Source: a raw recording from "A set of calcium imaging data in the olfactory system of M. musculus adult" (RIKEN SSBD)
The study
In vivo two-photon GCaMP imaging (variant not recorded) of sensory neurons, their axon terminals in glomeruli, and mitral/tufted cells, comparing activity during nasal airflow and during odors at several dilutions.

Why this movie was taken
It is one of many recordings in a series, here amyl acetate 1:100000 (inferred from the file label) with periodic airflow, one artificial sniff per 0.6 s (inferred). The target is mitral/tufted cells, probably their dendrites in glomeruli (inferred). Both panels show the same 509 x 24 µm strip, 0.66 µm per displayed pixel. Top, gray: lightly smoothed fluorescence. Bottom: dF/F against the 41-46 s mean, 4 µm blur; black no change, red +30%, yellow +80%, white +150% or more, blue -25%, cyan -50%. The 188 frames, 0.106 s apart, each average 3 scans and cover 41.0-60.8 s of a 315 s recording. Stimulus times were not recorded; the first of six odor presentations is inferred at about 48 s from other sampled trials. There is no breathing trace, and no motion, bleaching or detector-offset correction. The recording was not chosen for its content and may be uneventful.

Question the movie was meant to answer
Does fluorescence in this strip change with the sniff cycle or around the inferred odor time, and if so where and when?

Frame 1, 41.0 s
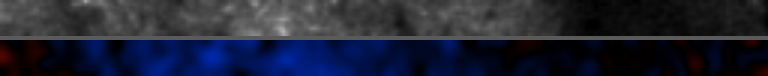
Mitral and tufted cells are the output neurons of the olfactory bulb, and this strip probably crosses their apical dendritic tufts in several glomeruli. In each glomerulus, axons of sensory neurons that share one odorant receptor release glutamate onto the tufts, while periglomerular and other local interneurons shape the response. Calcium enters the dendrites through voltage-gated channels and NMDA receptors, so GCaMP reports the resulting excitation, smoothed by the sensor's slow kinetics. In other work, airflow alone can drive this pathway, partly because some sensory neurons respond to mechanical force (PMC12506969). The experiment asks whether each artificial sniff paces these cells, and whether dilute amyl acetate, inferred to arrive near 48 s, adds to or disrupts that rhythm.

No odor is expected yet. GCaMP-bearing neuropil fills most of the strip, with mottled texture and dimmer gaps but no clear glomerular borders; one end is nearly dark and probably holds little labelled dendrite. Across the central neuropil, GCaMP sits modestly below its 41–46 s mean, by about 10%, while the tufts beside the dim end are within a few percent of theirs and the dim end scatters around zero, as noise would. The central dendrites are probably in a calcium trough shared by neighboring tufts, between bouts of airflow-driven or spontaneous activity, although a small focus shift could also dim them. One frame cannot establish a sniff rhythm.

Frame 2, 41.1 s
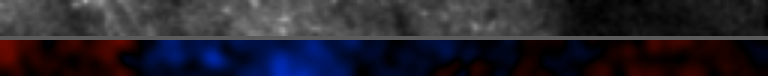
The dendritic tufts at the end opposite the dim region may be starting to take up calcium while their neighbours stay in the trough. Over roughly the outer 85 µm, GCaMP moves from near or slightly below its mean to about 5% above it, up to 12% at the outer edge, while the central neuropil remains about 5-15% below. A rise within 0.1 s is feasible for GCaMP when a volley of glutamate depolarizes the tufts. The patch is about as wide as a mouse glomerulus (median effective diameter 78 µm, PMC12686850), so one receptor channel could be firing earlier in the sniff than the next, but no glomerular border confirms that.

The step is small and so far a single frame. Fine texture also changes in that patch, so tissue movement could contribute, and the dim, sparsely labelled end turns weakly positive too, which points to noise or a small baseline shift. The trough I called shared now looks less uniform; a sniff rhythm would require this rise to recur about every 0.6 s.

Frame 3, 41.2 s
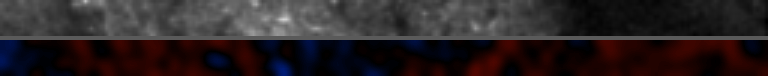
The central dendritic tufts leave their trough, with GCaMP rising from about 10% below its mean to near it, apart from a few small patches still below. The outer patch I suggested was taking up calcium does the reverse, dropping from about 5% above its mean to near it, and slightly below it at the extreme edge.

Clearing calcium and releasing it from GCaMP usually takes a few hundred milliseconds, so losing the whole of that small rise in about 0.1 s could as well be noise or tissue movement as a real calcium transient. The central rise is fast enough to be calcium entry, perhaps as airflow-driven sensory axons release glutamate. However, it only reaches baseline, and the sparsely labelled end remains weakly positive, so a small focus or baseline shift could explain it equally well. No sniff-locked response is established yet; the central recovery would need to hold or grow, then recur with the airflow.

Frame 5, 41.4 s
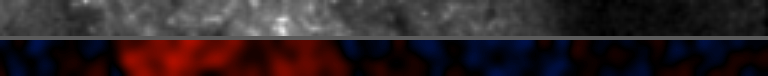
Mitral and tufted cell dendrites in one part of the strip are now probably taking up calcium together. Across about 150 µm, GCaMP climbs over two successive frames from near its mean to roughly 8-15% above it, strongest in the portion farther from the dim end, where it locally reaches 20%. A build-up over 0.2 s suits glutamate release from sensory axons opening calcium entry in the tufts, followed by the sensor's slower rise.

The active neuropil has a fairly sharp outer edge beside one of the dimmer gaps, so that gap may be a glomerular border. A weaker seam splits the active stretch, so it may contain two co-active glomeruli. Neighbouring tufts stay near their mean or fall a few percent below it, and the sparsely labelled end scatters around zero, which weakens my baseline-shift explanation. Local tissue motion remains possible. This precedes the inferred odor, so airflow or spontaneous input is the likelier drive; recurrence near 0.6 s would favour airflow.

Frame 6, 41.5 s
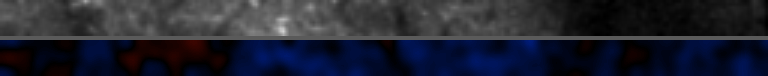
The tufts that seemed to be taking up calcium lose most of that signal within one frame, and much of the central neuropil returns to a trough. The active part farther from the dim end falls from about 15% above its mean to just above it, while the part across the seam drops to about 6% below. Their different endpoints modestly support two separate glomerular units.

Calcium extrusion and GCaMP unbinding would normally leave a longer tail, so something besides real decay may sharpen this fall. Neighbouring tufts that never brightened also dip, and so does part of the sparsely labelled end, which suggests that a focus or baseline shift adds to it. The central dip resembles the one 0.5 s earlier, roughly a sniff period, but one return cannot establish airflow pacing. The same 150 µm stretch would need to brighten again near 42.0 s.

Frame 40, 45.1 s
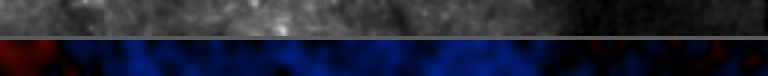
The dendritic tufts follow a repeating calcium rhythm around an unchanged resting state, probably paced by airflow: the central signal has recurred every 0.60 s with nearly constant timing for about six sniffs. In the latest cycle the central tufts climb over 0.3 s from about 14% below their mean to 18% above, locally 25%, with the part farther from the dim end reaching about 12%, and then return to a trough. The stretch largely matches the one that brightened at 41.4 s. Tufts beside the dim end move less, rising only about 5-8% at 44.2 and 44.7 s, slightly before the centre peaks.

The outermost tufts rise as the centre falls, as they did at 41.1 s, so that change may not have been noise. Different phases suggest separate glomeruli with different receptor latencies or local inhibition. Bright processes intensify nearly in place, favouring calcium, but the final central fall, about 17 percentage points in 0.1 s, is fast for GCaMP, so sniff-locked or pulse-driven tissue motion may contribute. The inferred odor has not arrived.

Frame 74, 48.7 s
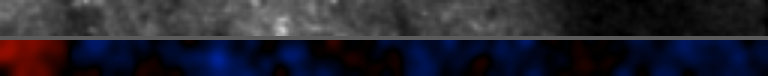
The mitral and tufted cell dendrites still follow the sniff-like rhythm 3.6 s later, with no clear odor response in this first cycle after the inferred onset. The central tufts climb from about 13% below their mean to 16% above it over 0.3 s, then fall below it again by 48.7 s. That peak matches the one before the inferred odor, so the very dilute amyl acetate may have little effect here, act only after several sniffs, or not have arrived yet.

The tufts beside the dim end had their own short bout, rising 11-13% at 46.0 and 46.6 s, one sniff apart, while the centre stayed within a few percent of its mean, then sinking to about 10% below at 47.6 s. Their coupling to airflow therefore seems intermittent and independent of the centre's, as expected of a separate glomerulus. In the latest cycle they barely move. The tufts nearer the strip's middle brighten about 0.1 s before those across the seam, and the outermost tufts again oppose the centre, recovering to about 13% above their mean as it drops.

A bright central process changes shape through the cycle, so motion may mix with calcium; because the labelled texture jitters sideways by only about 0.2 µm and not with the central rhythm, a small focus change or tilt is the likelier form.

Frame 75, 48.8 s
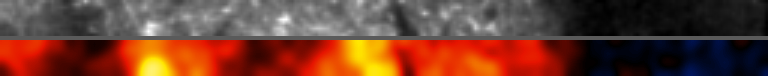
The mitral and tufted cell dendrites are probably beginning their first odor response, about 0.8 s after the inferred onset. Within one frame, GCaMP in most of the labelled neuropil goes from its trough to roughly 20-60% above its mean, beyond the earlier peaks of about 15-20%. Amyl acetate probably recruits more sensory axons, whose near-synchronous glutamate release opens calcium entry in several glomeruli at once.

Two patches about 140 µm apart respond most, reaching about 80-100%. The tufts between them, which carried the strongest airflow rhythm, reach only about 18%, no more than an ordinary sniff peak, as expected if glomeruli differ in receptor sensitivity and if odor and airflow favour different ones. A dark gap beside the central patch gains least among its neighbours, about 25%, and may be a vessel or glomerular border. The outermost tufts, already raised, climb further to nearly 30% instead of opposing the rest.

The sparsely labelled end stays near zero, arguing against a field-wide baseline shift. Fine texture also sharpens, so a focus shift could add to this abrupt step; a sustained rise would favour calcium. My suggestion that this dilution has little effect now looks less likely.

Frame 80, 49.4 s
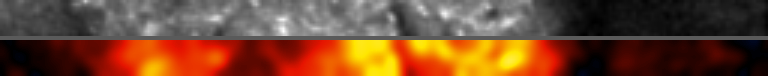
The mitral and tufted cell dendrites complete a strong, probably odor-evoked calcium burst, then partly recover within one sniff period. GCaMP jumps at 48.9 s and peaks around 49.0 s, at roughly 80-150% above its mean across most of the labelled neuropil. It then falls over about 0.3 s, a slower decline than the abrupt rise, as expected when glutamate release wanes and calcium is extruded. Fine processes brighten and fade in place, and the sparsely labelled end stays near zero, so focus shift now looks a minor contributor.

The tufts beside the dim end lagged at 48.8 s but become among the strongest, saturating at 49.0-49.2 s and fading later, so my picture of two dominant patches was premature. An oblique, less responsive seam bounds the patch farthest from the dim end, probably a glomerular border. The outermost tufts gain little and return to baseline by 49.3 s.

By 49.4 s the responsive tufts remain about 30-80% above their mean, far above their pre-odor troughs, so the next sniff may build on residual calcium.

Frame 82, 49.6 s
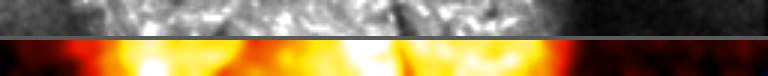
The mitral and tufted cell dendrites fire a second large calcium burst, beginning about 0.6 s after the first. That is close to one inferred sniff, so odor input probably arrives in airflow-paced volleys rather than as one steady drive. GCaMP climbs from about 30-80% above its mean to roughly 80-150% in the main responsive tufts, with parts of two patches saturating, so residual calcium probably lifts this peak.

The order of recruitment repeats. At 49.5 s the central patch and the one farthest from the dim end have already gained 45-50 percentage points, while the tufts beside the dim end have gained only about 7; they then jump by more than 40 points 0.1 s later. The two patches I called prematurely dominant are better described as early responders, perhaps because their receptors are more sensitive or inhibition delays their neighbour. In other work, onset latency is likewise set largely by the glomerulus, over a range of about 150 ms (PMC6397951). Tufts between the two patches also rise, to about 65%, from input of their own or out-of-focus light.

Processes brighten in place and the sparsely labelled end stays near zero, favouring calcium over motion.

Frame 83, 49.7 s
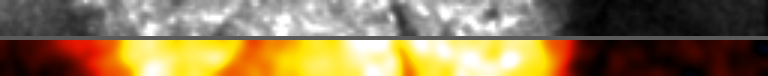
The mitral and tufted cell dendrites hold near the peak of their second burst, and the handover between patches continues. The central patch and the one farthest from the dim end, which rose first, have stopped climbing and lose a little of their saturated area. The tufts beside the dim end still gain, with small foci now approaching or reaching 150% above their mean. Calcium entry and clearance are probably close to balanced in the early responders, while the late patch is still taking up calcium or its GCaMP is still catching up.

The late patch also faded last in the first burst, so its delay looks like a stable property of that glomerulus, perhaps slower receptor input or early local inhibition. The less responsive seams stay in place and the sparsely labelled end only flickers near zero, so neither motion nor a field-wide shift is needed to explain this.

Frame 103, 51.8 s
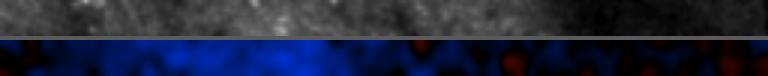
The mitral and tufted cell dendrites have ended their odor burst and returned to a sniff-like resting rhythm. After 49.7 s the second burst fell by about half in 0.2-0.3 s. A third, weaker volley followed one sniff later: the patch farthest from the dim end rose again from about 28% to 46% above its mean at 50.1-50.2 s, and the central patch held near 40%. The tufts beside the dim end took no clear part and kept declining. Most tufts were back near their mean by 50.5 s, with a remnant of about 10% in the central patch until about 50.8 s. Odor may have been clearing, or receptor adaptation and local inhibition may have cut sensory input despite continuing odor; the late patch dropping out first suggests that its input was nearest to threshold.

The rhythm that remains is as large as before the odor. The tufts between the two patches swing from about 21% below their mean at 51.2 s to 5% above at 51.5 s, then back to 15% below, so the deep trough alone needs no special post-odor inhibition. The patch farthest from the dim end peaks near 18% at 51.5 s, and the tufts beside the dim end reach about 9% and fade 0.1 s later than the centre, as they did in the burst.

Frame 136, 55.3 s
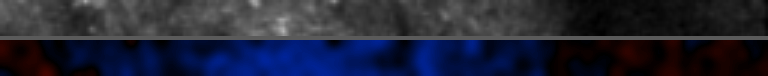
The mitral and tufted cell dendrites stay at rest about six sniffs later, with the sniff-like rhythm continuing at its pre-odor strength and no second odor burst. The central tufts still swing by about 25 percentage points in most cycles, peaking 14-16% above their mean at 53.8-53.9 and 54.5 s, which argues against lasting adaptation or inhibition of their airflow-driven input. The latest cycle is a smaller one: the centre reaches only about 5% above its mean at 55.1 s before returning to 12% below.

The tufts beside the dim end stay mostly a few percent below their mean and sink to about 12% below near 54.8 s, although they joined the odor burst strongly, so little airflow drive reaches them in this stretch. The outermost tufts lead again, rising to about 15% at 54.9 s while the centre is still low. The patch farthest from the dim end outlasts the others this time, so fading order in these small cycles is not fixed.

The sparsely labelled end also brightens slightly, and the centre drops by about 12 points within one frame, so sniff-locked motion may contribute to this small rhythm.

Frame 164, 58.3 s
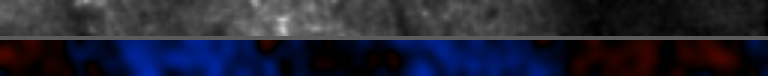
The mitral and tufted cell dendrites remain in their resting state about five sniffs later, and which tufts follow the airflow best has shifted during the interval. The tufts across the dark gap, beside the dim end, had a bout of sniff-paced activity, rising about 6-13% at 55.6, 56.3 and 56.7 s, then fell back to 5-10% below their mean for most of the latest cycle. Their earlier bout near 46 s looked similar, so this glomerulus probably couples to airflow intermittently rather than not at all.

The central tufts continue as before, climbing from about 14% below their mean at 57.7 s to 11% above it at 58.1-58.2 s, then falling to slightly below it. The sharp boundary at the dark gap in this cycle supports separate glomeruli with independently varying input, from changing sensory drive or local inhibition.

The outermost tufts oppose the centre through most of the interval, standing 10-14% above their mean near 57.2 s while it is in its trough, but in the latest cycle they rise weakly with it. A bright central process shifts shape as it brightens, and the centre drops about 14 points within one frame, so motion may still contribute.

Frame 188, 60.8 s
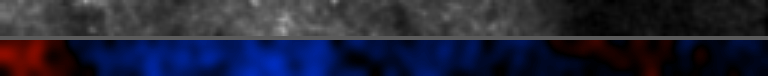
The mitral and tufted cell dendrites remain in their resting rhythm, with no second odor burst in this cycle, about 12 s after the first. GCaMP in the central tufts climbs from about 9% below its mean at 60.3 s to 12% above it at 60.5 s, locally near 20%, then falls back to a trough by 60.7-60.8 s. The rhythm has kept its 0.60 s period and its timing throughout, with the same average size after the odor as before, which fits airflow-paced input that a brief odor burst leaves unchanged.

Tufts across the dark gap, beside the dim end, stay near or slightly below their mean throughout this cycle. They joined the odor burst strongly but followed the airflow only in short bouts, so their receptor channel probably responds to amyl acetate and couples only intermittently to airflow.

The outermost tufts oppose the centre again, dipping as it peaks and regaining about 12% as it falls. Delayed input or local inhibition could produce this, but the bright central process changes shape and the centre falls quickly, so sniff-locked tissue motion remains an alternative for this small rhythm. It explains the much larger, slower-decaying odor burst poorly.

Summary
Mitral and tufted cell dendrites receive glutamate from olfactory sensory axons in glomeruli, and GCaMP reports the calcium that enters as they depolarize. Central tufts probably follow airflow-paced input: their signal repeats every 0.60 s with nearly constant timing throughout, typically from 10-20% below the mean to 5-18% above it, and is as large after the odor event as before it.

At 48.8 s, most labelled neuropil jumped above this range. A burst of roughly 80-150% peaked near 49.0 s and partly recovered by 49.4 s; a second peaked at 49.6-49.7 s. A third, weaker volley of about 45% followed at 50.1-50.2 s in the patch farthest from the dim end, while the central patch held near 40%. The tufts beside the dim end lagged the two early patches by a small fraction of a sniff and took no clear part in the third. This is probably odor input delivered over about three sniffs.

The burst fell by half in about 0.2-0.3 s after its second peak and was essentially over by 50.5 s, a decline compatible with calcium clearance and GCaMP. The rhythm then continued to 60.8 s, varying from cycle to cycle, with no second burst.

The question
Largely answered. Fluorescence changes periodically at the inferred sniff interval, most clearly in the central tufts and before and after the odor event alike. Such regularity suits mechanical pacing, but without a breathing or airflow trace, sniff locking is unproven. Sideways tissue jitter is only about 0.2 µm and does not follow the central rhythm; a small focus change or tilt could still produce part of it, since a bright central process changes shape through the cycle and the outermost tufts run nearly opposite to the centre.

A much larger change begins at 48.8 s, about 0.8 s after the inferred odor time. It covers most labelled neuropil, peaks near 49.0 and 49.6 s, and ends by 50.5 s. An odor response is likely. The dim end's nearly flat signal excludes an added offset but not focus shift, since little label lies there. Repeated presentations with recorded timing are needed.

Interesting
1. Tufts beside the dim end joined both large bursts after the two early patches, by roughly 0.04 s in the first and 0.08 s in the second, less than one frame. Their glomerulus may have slower receptor input or stronger early inhibition; in other work, onset latency is largely set by the glomerulus (PMC6397951). Confidence is moderate that the lag is real, low on cause. Faster imaging across trials and concentrations, with local GABA block, would test this.

2. Odor and airflow favour different tufts. The central tufts with the strongest 0.6 s rhythm lie between the two early patches and reached only about 80% in the burst, against 125-140% in those patches; the central odor patch itself follows the rhythm weakly. Tufts beside the dim end burst strongly but followed the airflow only in bouts near 46 and 56 s. Odor sensitivity and airflow coupling may differ between glomeruli, and coupling may wax and wane. Confidence is moderate for the pattern and low for the cause. Varying airflow without odor, alongside a calcium-insensitive label, would separate neural drive from motion.

3. The response lasted only about 1.7 s and its last volley was both weaker and spatially restricted, after which the airflow rhythm resumed undiminished. Brief delivery, rapid receptor adaptation or feedback inhibition could truncate it; the unchanged rhythm argues against broad, lasting inhibition. Confidence is low on cause. Recorded odor concentration, paired imaging of sensory axon terminals and a structural reference channel would distinguish them.

